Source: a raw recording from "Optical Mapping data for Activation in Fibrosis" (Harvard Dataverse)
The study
Voltage-dye optical mapping of paced atria from 7 animals, 3 control and 4 with a history of persistent atrial fibrillation (AF), each paced from four sites, to compare electrical activation.

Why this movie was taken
It is one recording of that set, not chosen for what it shows. It films the left atrial roof (epicardium) of an isolated, perfused goat heart, animal G19013, after at least 6 months of induced AF; any arrhythmia was shocked away before pacing. Dye di-4-ANEPPS; blebbistatin suppresses contraction. Pacing is from the 'top' (aortic side) electrode, which may not match the screen side: S1 train every 500-600 ms, then one premature S2. Stimulus instants are not given; analysis windows from movie start are 53-143 ms (last S1) and 293-378 ms (S2; listed coupling 210 ms, unverified). Left: raw fluorescence. Right: same field, -dF/F against the first 40 ms, black -0.4% to white 3.8%, brighter = depolarised, lightly smoothed. Field 17 x 17 mm; 500 frames, 1.98 ms each (6 camera frames averaged), 1.707-2.697 s of an 8 s recording. Dim areas are noisy; drift and motion are uncorrected.

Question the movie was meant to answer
When, where and in what pattern does the mapped area depolarise and recover around the regular and premature stimuli?

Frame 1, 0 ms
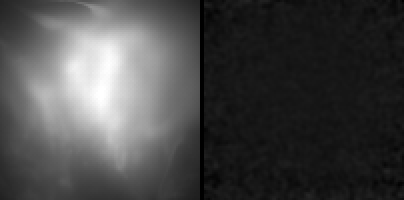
The left atrial roof is a thin sheet of myocytes joined by gap junctions, in which a paced cell's sodium current depolarises its neighbours so that excitation spreads as a wave. Calcium current then sustains each action potential and potassium currents end it, and only after sodium channels recover can the cell fire again. In other work, months of AF shorten atrial action potentials and refractoriness, and fibrosis between muscle bundles can make conduction slow and uneven. The experiment probes both properties: the last regular S1 stimulus tests conduction through rested tissue, and the early S2 tests it when recovery may be incomplete.

At this moment the atrium is most likely in diastole, its myocytes held near resting potential by inward-rectifier potassium current and awaiting S1. The di-4-ANEPPS voltage signal is uniformly low, with only fine noise and no wavefront or patch of depolarised cells, so neither a paced wave nor AF is evident. Because this frame belongs to the 40 ms baseline, that flatness shows no departure from the baseline rather than an absolute voltage. The uneven raw fluorescence probably reflects dye loading, illumination and tissue curvature, so the brighter central wall is not more depolarised; the dim margins will simply report voltage less reliably.

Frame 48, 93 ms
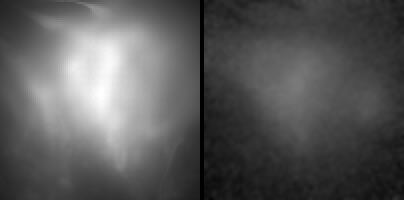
The left atrial roof leaves diastole and depolarises, most likely as the last S1 wave arrives. Its myocytes stay at baseline through about 70 ms. A faint rise then appears by 75-77 ms as one compact patch in the upper central wall, on the flank side of the central ridge. The patch widens toward the centre, and by 93 ms the di-4-ANEPPS voltage signal is clearly up there, with a weaker separate patch on the far side. This fits sodium-current upstrokes passing from cell to cell through gap junctions: at typical atrial speeds of 0.5-1 m/s, a wave needs roughly 17-34 ms to cross this field.

No front enters from an edge; excitation seems to spread outward from inside the field. The upper patch also climbs in two steps, slowing after about 85 ms well below its eventual level. Both features suggest excitation surfacing from deeper bundles, because the dye sums light through the wall's depth, although scattered light could also blur a surface wave this way. The weak lower margin may be activating later, but its dim tissue could also under-report voltage, so this is not yet evidence of fibrotic delay.

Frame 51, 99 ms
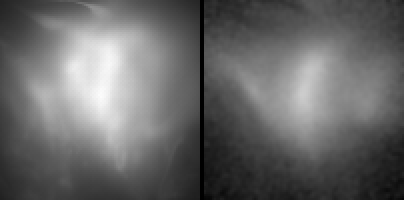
The main sodium-current upstroke is now sweeping the central left atrial roof. The voltage signal there roughly doubles in 6 ms, after climbing only slowly from 77 to 93 ms. That makes the earlier rise look more like the foot of the response, probably from light scattered from neighbouring or deeper cells already firing, plus current leaking ahead through gap junctions.

The strongest depolarisation forms an oblique strip in the central wall, which brightens in place rather than travelling. The side patch gains signal and begins to merge with it, while a second oblique band sharpens along the opposite flank. These strips may follow muscle bundles, although different fractional dye responses could also produce them, and slight motion could exaggerate the flank band.

Such near-simultaneous activation favours a broad front or excitation surfacing from depth. The depolarised area reaches slightly further toward the lower margin, but most of that margin stays near baseline. Later activation is possible, though still not evidence of fibrotic delay.

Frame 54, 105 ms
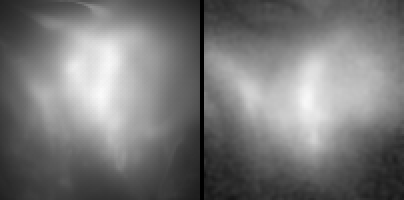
The left atrial roof is now depolarised across most of its middle, and excitation is extending toward the lower margin. The central strip's voltage signal climbs steeply to 103 ms, then gains less by 105 ms. Its myocytes are probably finishing the sodium-current upstroke as calcium current begins to support the early plateau, although the strip is also nearing the top of the display range.

Cells in the side patch and opposite flank are still rising quickly and now join the centre into one active sheet, as expected when gap junctions keep these regions coupled. The depolarised area also pushes down the lower end of the central ridge, so the earlier in-place brightening gains a spreading component. The small bright spot there lies along a fluorescence ridge, so slight motion could exaggerate it.

The lower side beneath the flank starts to rise while the opposite lower corner stays near baseline. This strengthens the case for later activation there, but dim tissue and path length remain alternatives to fibrotic slowing.

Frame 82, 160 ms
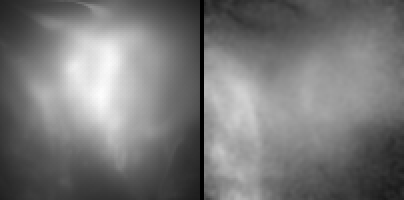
The left atrial roof finishes its activation and starts to repolarise. Cells beneath the flank, still low at 105 ms, depolarise strongly by 115 ms, and the wave reaches the lower margin on that side by about 118-123 ms. From the flank's border to that margin it covers roughly 7 mm in 16 ms, or 0.4-0.5 m/s. That is close to epicardial speeds in goat AF in other work (about 0.5-0.6 m/s, PMC11291310) but slower than in two control recordings of this set, whose apparent speeds are 1 m/s or more. Fibrosis, fibre direction or the wave's angle to the surface could each contribute. The flank's sharp inner border stays put through 160 ms, so it is not a moving front; it is probably a fold or bundle edge, or a step in dye response.

The central strip fades from about 110 ms onward with no flat plateau, and the flank follows while staying higher. Potassium currents are probably outweighing calcium current. AF remodelling is known to reduce calcium current, but this decline cannot be attributed to it: the two controls have one shorter and one longer action potential than this tissue. The flank's later activation or larger fractional signal could explain why it stays higher.

The opposite lower corner rises by only about 0.5%, at about the same time as its neighbours, so my earlier suggestion of late activation there is weakened; sparse myocardium, poor signal or scattered light is likelier.

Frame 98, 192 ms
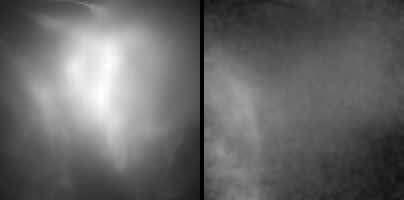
The left atrial roof continues to repolarise as one coupled sheet. Across the central wall the voltage signal falls steadily and loses very roughly 40-45% of what remained at 160 ms, with no flat plateau, rebound or new wavefront. Delayed-rectifier potassium currents are probably pulling the myocytes down while calcium current inactivates; inward-rectifier current should add to this as they near rest.

The whole area dims together rather than behind a moving edge, as expected when recovery lasts far longer than the spread of activation. The faint central strip blends into its neighbours by about 182 ms. Gap-junction current may be evening out their voltages, although a shrinking signal would also hide the strip.

The flank fades too, but seems to keep a larger share of its signal, so later activation or a longer action potential may add to any dye-response difference. Neither region is back at baseline, so recovery of sodium channels is probably still incomplete; uncorrected drift prevents a firm action-potential duration.

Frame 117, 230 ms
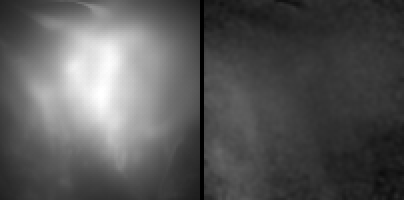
The left atrial roof is in the last phase of repolarisation and approaches rest about 130 ms after its main upstroke. The central voltage signal loses very roughly half or more of what remained at 192 ms and now sits only slightly above baseline. As the myocytes near rest, inward-rectifier potassium current probably does most of the work, as delayed rectifiers close.

Recovery now looks graded: the side away from the flank dims first, while the flank and the lower tissue beneath it keep the most signal. By about 210 ms the tissue just inside the flank's border is also brighter than the far side, so the gradient is no longer confined to a local step in dye response. The late-activated side thus seems to recover last, although drift could tilt these small signals.

No S2 response has appeared. Returning to negative voltage should free sodium channels from inactivation, probably latest near the flank, where an early S2 wave might be slowed.

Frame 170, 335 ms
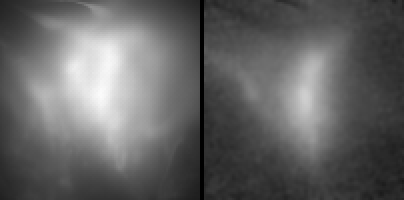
The left atrial roof finishes repolarising and is then re-excited, almost certainly by S2. Its voltage signal falls to near baseline by 281-299 ms, with the flank and the tissue beneath it dimming last. That return makes drift a less likely cause of the recovery gradient and supports later recovery on that side.

A faint rise appears by about 305-309 ms in the same upper central patch that led S1, and the patch slowly widens. By 335 ms the central strip is strongly depolarised, so enough sodium channels there have recovered to support a new upstroke. Excitation again emerges inside the field with no front entering from an edge, which fits a shared route, perhaps up from a deeper bundle, or a shared optical bias. The centre fires about 235 ms after its S1 upstroke; if the coupling really was 210 ms, S2 lost some 25 ms to slower capture or conduction before reaching the field.

The flank's inner border has brightened, while tissue beyond and beneath it stays low. Incomplete recovery could be slowing the wave there, but S1 also reached that tissue late. The far side also remains weak, and its patch, which rose nearly with the centre in S1, has not yet clearly risen.

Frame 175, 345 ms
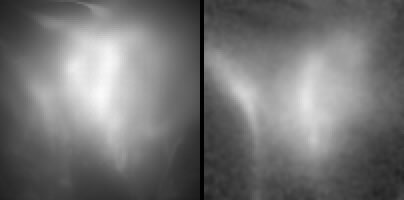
The S2 wave now spreads outward from the central left atrial roof. The central strip gains little more voltage signal after about 341 ms, so its myocytes are probably past most of their sodium-current upstroke. Gap-junction current from them appears to be recruiting neighbours. The depolarised edge moves progressively into the far side, some 12 ms after the central strip and at roughly 0.35-0.45 m/s. S1 fired the same tissue within about 2-4 ms of the strip, with a separate patch rising there almost together with the centre. This time that patch does not lead, so S2 has probably lost or delayed a second entry to the far side and must cross the roof instead. The far side recovered before the flank, so incomplete sodium-channel recovery alone explains this poorly.

Cells along the flank's inner border depolarise strongly, and the activation extends down that border toward the lower margin. The border fires about 8 ms after the strip, much as with S1, and again stays fixed while tissue beyond it remains low. This fits an anatomical edge bounding late-recovering muscle, where the wave is delayed or possibly blocked. S1 also activated that tissue about 10-15 ms after the centre, so S2-specific slowing inside the flank is not yet shown.

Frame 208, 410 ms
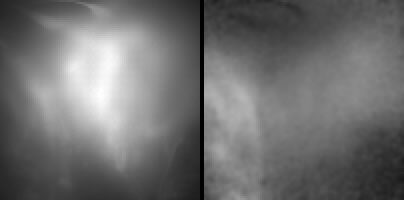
The left atrial roof completes a slow S2 activation, and most of it then begins to repolarise. The flank is delayed rather than blocked. Tissue beyond its border shows only a partial, stalled rise at 356 ms, probably light or current from the border or a deeper layer, while the lower tissue just starts to rise. A second, steeper upstroke then widens outward from the border and strengthens below by 366 ms, leaving an unexcited pocket that fills by 376 ms. The lower margin follows by about 380-385 ms.

These cells fire roughly 30-50 ms after the centre, against 10-25 ms with S1, and apparent speed across the flank falls from about 0.5 to 0.1 m/s, so slowing specific to S2 is now supported. This tissue recovered last, so incompletely available sodium channels may have weakened its upstrokes. Yet its optical signal was about 90% recovered some 40 ms before S2 reached the border, so refractoriness outlasting repolarisation, or poor coupling at the border, may also be needed. Fibrosis could add detours, and converging waves could explain the pocket, but neither is proven.

The centre fades from 356 ms, and by 410 ms the late-firing flank keeps more signal. Despite this dispersion, no wave re-enters the centre. The opposite lower corner again stays low, supporting poor signal or sparse muscle.

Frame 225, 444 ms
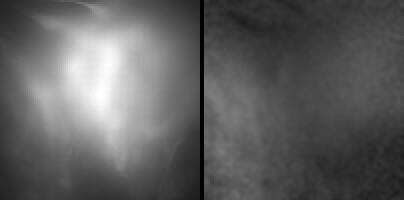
The left atrial roof repolarises from the S2 beat as one coupled sheet, with no new upstroke or returning wave. Very roughly half of the central voltage signal at 410 ms is gone by 444 ms, about 110 ms after those cells fired. The steady fall fits potassium currents outweighing a fading calcium current.

The central strip has recovered furthest, with about a quarter of its peak left. The upper central wall where S2 first appeared looks closest to baseline, but its signal was small throughout and in proportion it still holds about a third. The flank keeps about half of its peak, as expected for cells that fired some 30-50 ms later. The side away from the flank also stays slightly above the centre, whereas after S1 the two were about level at a similar stage. Because S2 spread outward to that side, its later recovery probably reflects later activation, though drift could contribute.

The step across the flank's border shrinks in place, so recovery does not travel as a front. Staggered recovery alone has not produced visible re-entry here.

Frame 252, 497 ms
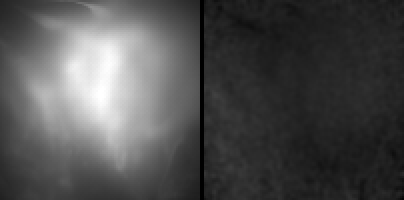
The left atrial roof completes repolarisation after S2 and returns almost to rest as one coupled sheet. The voltage signal sinks steadily with no new upstroke. The centre is near baseline by about 479 ms, the side away from the flank joins it, and only a faint excess remains over the flank and lower tissue by 497 ms. Inward-rectifier potassium current is probably completing this descent.

The late-firing flank has nearly caught up because its premature action potential is shorter. Its signal falls to 30% of peak about 105 ms after the S2 upstroke, against about 125 ms after S1, and the upper central wall shortens by a similar amount. The central strip and far side barely change. Restitution predicts shortening after a brief rest, most where that rest was shortest, as in the late-recovering flank; current drawn by already-repolarised neighbours could help. The flank's two-step upstroke and drift make the exact size tentative.

With the sheet nearly uniform, little recovery gradient remains to support re-entry, and none is visible. The slowed S2 wave has left no sustained arrhythmia so far.

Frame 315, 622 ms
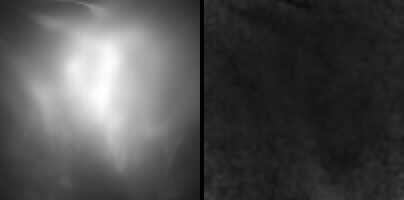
The left atrial roof settles into diastole after S2 and stays there, with no spontaneous beat or returning wave. A faint excess of voltage signal over the flank and the tissue beneath it fades between 497 and about 540-560 ms, as those last-fired myocytes probably complete repolarisation and inward-rectifier current holds them near rest. The flank's signal falls to a tenth of its peak about 160 ms after its S2 upstroke begins in earnest, against about 180 ms after S1. The late tail therefore agrees with a shortened premature action potential there, though drift blurs both endpoints.

From about 558 ms, weak signals at the upper fold and lower margin stay in place along fluorescence edges, which favours slight motion over new depolarisation.

The quiet sheet has had time to regain sodium-channel availability. Slow, uneven S2 conduction did not start re-entry in this field, even in an atrium with a history of AF; one stimulus cannot exclude vulnerability at other couplings or sites.

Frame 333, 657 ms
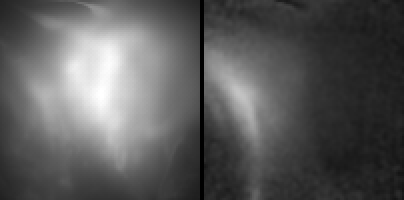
A new wave now excites the left atrial roof, ending its diastole by a different route from S1 or S2. The voltage signal is flat through 640 ms. By 641-643 ms myocytes at the upper end of the flank's inner border, at the edge of the field, begin to depolarise, and by 645 ms an oblique band along the border has joined them. The band lights almost together along its upper stretch, then lengthens downward, reaching the lower margin by 657 ms at very roughly 0.5-0.6 m/s. A weaker rise spreads toward the centre, probably sodium-current upstrokes starting there plus scattered light, while the far side stays near baseline. That spread makes motion alone unlikely.

Because this beat starts at the side, the central onset of S1 and S2 probably reflected their route rather than optical bias alone.

It appears about 335 ms after S2 first did, and about 310 ms after S2 fired this border, following prolonged quiet. A sinus or ectopic beat entering from outside the field therefore seems likelier than S2 re-entry. An unlisted stimulus is possible: at this border the delay from S1 is near 550 ms, but the same electrode should reproduce the S1 pattern.

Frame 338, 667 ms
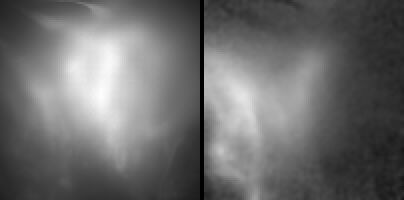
The new beat spreads both ways from the flank's inner border, making the flank an early region and the central wall a follower. The border band gains voltage signal throughout. A weaker strip beyond it appears by 659-661 ms, and the two merge by 665 ms as the flank fills in. The lower flank joins from 663 ms, with a brighter spot that could be a local breakthrough or exaggerated signal in dim tissue.

Toward the centre, depolarisation sharpens into an oblique strip from about 661 ms, some 15-20 ms after the border and very roughly 0.3 m/s away. Its return under a different route suggests a lasting bundle or dye-response feature, while the far side still lags near baseline.

The flank's prompt activation after long rest shows that its S2 delay was no fixed block. It fits incomplete sodium-channel recovery after S2, although the changed direction of approach could also avoid a slow fibrotic path.

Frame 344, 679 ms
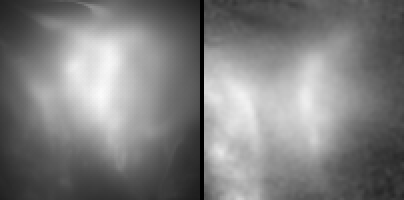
The new beat crosses the central left atrial roof and starts recruiting the far side, so excitation now runs from flank to centre to far side. Myocytes in the central strip depolarise steeply from 667 to about 673 ms, then gain less signal, as expected when the sodium-current upstroke gives way to the early plateau. The strip's lower end follows by 675-677 ms. A diffuse rise then spreads beyond it by 679 ms, probably as gap-junction current brings far-side cells to threshold, with some scattered light. The lower flank also fills toward the margin, while the opposite lower corner stays near baseline.

The wave takes very roughly 28 ms to travel some 10 mm from the border, about 0.35-0.4 m/s. The far side fires some 12 ms after the central strip, the same lag as with S2. Because this tissue is rested, incomplete recovery need not explain that earlier lag. S1 instead fired the far side almost together with the strip, so a separate entry to the far side, absent for both later beats, is the likelier difference. Conduction across muscle bundles, with or without fibrosis, could set the slow crossing, although depth and optical blur limit the estimate. The strip's fixed place along a fluorescence ridge again suggests a lasting structural or optical feature.

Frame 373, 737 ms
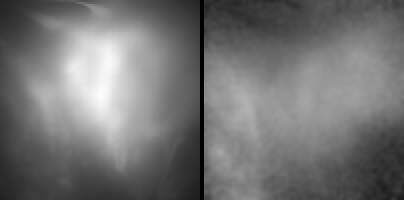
The left atrial roof completes the new beat's activation and then repolarises together. Between 677 and 684 ms the wave spreads through the far side to its margin, and signal there tops out by about 697 ms. The field thus takes some 35-45 ms to activate from the flank's inner border.

The opposite lower corner again rises by only about 0.5%, behind a fixed limit and with no delay of its own. It has now responded this weakly to waves from two routes, which further favours poor signal or sparse muscle over a direction-dependent block.

Signal in the centre and flank then falls with no flat plateau, followed by the far side, as potassium currents probably outweigh calcium current. By 737 ms the flank, which stayed highest after S1 and S2, is only about level with the later-firing far side. This supports activation order as a major cause of the earlier recovery gradients, although the flank's larger fractional signal may still mask how far it has recovered. No new wave appears.

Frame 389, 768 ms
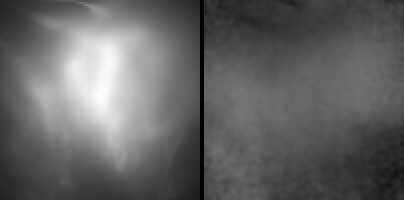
The left atrial roof keeps repolarising from the new beat as one coupled sheet, with no new upstroke or returning wave. The central voltage signal loses very roughly 40% of what remained at 737 ms, much as it did at a similar delay after S1. Recovery therefore follows a similar course despite the changed route, as expected if potassium currents outweighing calcium current within each myocyte set its pace.

The flank, which fired first, gives up its excess fastest. The step at its inner border stays in place but weakens until it is barely visible by 768 ms, leaving the far side about equal to the flank or slightly higher. After S1 the far side dimmed first, so this near-reversal strengthens activation order as the main source of the recovery gradients. A fixed dye-response difference alone would not change their direction. Gap-junction current may also even out neighbouring voltages, though small signals and drift limit the comparison.

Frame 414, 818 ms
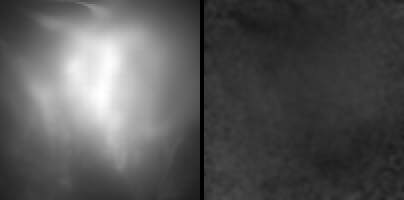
The left atrial roof completes most of its repolarisation from the new beat and approaches rest as one coupled sheet, with no further upstroke. The central voltage signal was already slowing its fall by 768 ms and keeps slowing to 818 ms as little signal remains. Myocytes near resting potential are probably drawn down the last step by inward-rectifier current, which weakens as they approach the potassium equilibrium potential.

The central strip is proportionally furthest recovered, while the flank with its lower tissue and the far side keep slight excesses. By 818 ms these are barely distinguishable, although the far side fired some 30 ms after the flank border. Activation order therefore cannot be the whole explanation I favoured earlier: the flank's action potentials last some 10-15 ms longer than the far side's, to 30% of peak, after both S1 and this beat, despite the reversed firing order. Gap-junction current may also even out recovery, and drift could affect the tail. After its long rest the flank's action potential is back to its S1 length of about 125 ms at this level, against roughly 105 ms for the S2 beat, so its S2 shortening was transient, as restitution after brief rest predicts.

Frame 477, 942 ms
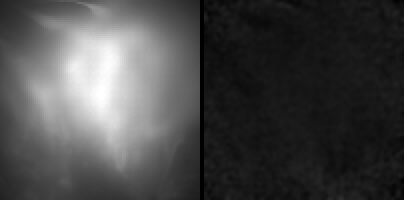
The left atrial roof finishes recovering from the third beat and returns to diastole, with no new upstroke or returning wave. The flank and its lower tissue still hold a small excess of voltage signal at 818 ms; it shrinks by 840 ms and is almost gone by about 859 ms, as inward-rectifier potassium current probably settles the last myocytes near rest. The flank's signal falls to a tenth of its peak about 180 ms after firing, close to its S1 course, though drift makes this endpoint uncertain.

From about 859 ms the sheet darkens slowly and almost uniformly, which suggests baseline drift more than continuing repolarisation; simple dye bleaching would push this signal the other way. A faint arc at the upper fold follows a fluorescence edge, so slight motion is likelier than firing.

About 300 ms have passed since this beat began. Goat AF in other work reactivates tissue roughly every 100 ms (PMC11291310), so this beat looks isolated, consistent with sinus or ectopic origin.

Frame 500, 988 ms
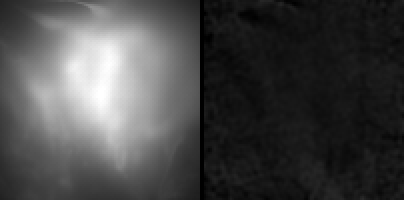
The left atrial roof stays in diastole until the recording ends, with no wavefront, ectopic beat or re-entry after the third beat. Its voltage signal remains low and nearly level, so inward-rectifier potassium current is probably holding the myocytes near rest while sodium channels remain available. The downward drift noted earlier continues at about half its pace.

The paired dark and bright marks at the upper fold sharpen along fluorescence edges. Opposite changes side by side fit slight tissue movement rather than neighbouring cells depolarising and hyperpolarising together. Small fluctuations near the lower margin stay in place and do not spread.

About 347 ms have now passed since the third beat began, barely longer than the 335 ms or so between its first appearance and that of S2. A steady focus firing at that interval would have been due only about 10 ms before the end, so its absence is weak evidence. A single ectopic beat, a sinus rhythm, a slightly slower focus or an unlisted stimulus all remain possible.

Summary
The left atrial roof is a sheet of gap-junction-coupled myocytes. Sodium current carries excitation from cell to cell, and potassium currents outweigh calcium current to restore rest. The sheet is at baseline until about 70 ms. The presumed S1 wave then emerges inside the field, from a patch in the upper central wall (75-93 ms), with a second patch on the far side; centre and far side fire together at about 95-99 ms, and the lower flank margin by about 118-123 ms. The voltage signal falls without a flat plateau and nears baseline by 281-299 ms, with the flank last. The presumed S2 wave starts in the same upper patch at about 305-309 ms and fires the centre at about 330 ms and the far side at about 342 ms, but the flank fills only at 356-376 ms and the lower margin at about 380-385 ms. Recovery is nearly complete by 497 ms, with a faint flank excess until about 540-560 ms. After a quiet interval, a third beat enters along the flank's inner border from the edge of the field at 641-645 ms, crosses the centre at about 667-673 ms and reaches the far margin by about 684 ms. The sheet recovers by about 859 ms and stays quiet to the end. No beat leads to visible re-entry.

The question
Partly answered. The order of events is clear: S1 and S2 both appear in the upper central wall and spread outward, with the flank late. The flank and lower margin lag the centre by about 10-25 ms with S1 and 30-50 ms with S2, and apparent speed across the flank falls from about 0.5 to 0.1 m/s. The far side lags by about 2 ms with S1 but 12 ms with S2. Recovery is graded rather than a front, with the flank last after both (192, 230, 444 ms). S2 shortens the flank's action potential from about 125 to 105 ms (to 30% of peak), while the central strip and far side barely change. Without stimulus times, capture delay is unknown; the S1-S2 interval at the centre is about 235 ms, some 25 ms above the listed coupling. Optical depth blur, drift and fixed dye-response differences limit velocities and durations. The dim lower corner away from the flank rises only about 0.5% and is uninterpretable. Two control recordings of the set activate faster and more evenly (S1 spread 4-9 ms against about 21 ms here) and barely slow with S2, but so few animals at different couplings cannot assign this to AF or fibrosis.

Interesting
1. The third beat (641-684 ms) enters by a different route. It could be sinus, ectopic or an unlisted stimulus; S2 re-entry seems unlikely. I am confident it is a real beat, but not of its origin. One control recording also shows extra beats after S2, so such a beat need not mark AF. The stimulus channel, an atrial electrogram and the rest of the 8 s recording would test this.

2. The flank delays S2 yet fires promptly in the third beat. Its signal was about 90% recovered some 40 ms before S2 arrived, so incomplete sodium-channel recovery, refractoriness outlasting repolarisation or direction-dependent coupling at its border could explain this. I am confident of the delay, not its cause. Varying S2 coupling from several sites, then staining the same tissue for fibrosis, fibre direction and connexins, would separate them.

3. S1 lights the far side almost together with the centre, through a separate patch; S2 and the third beat reach it only by crossing the roof. A deep connection that S2 failed to use in time could explain the first two beats; confidence is low to moderate. Simultaneous endocardial and epicardial mapping would test it.

4. Flank and far side nearly reverse their recovery order when the route changes (230 against 768 ms). The shift is about as large as the change in firing order, so activation order explains the reversal, but flank action potentials are also some 10-15 ms longer after S1 and the third beat; confidence is moderate. Microelectrode or ratiometric, motion-corrected recordings during pacing from both sides would test it.

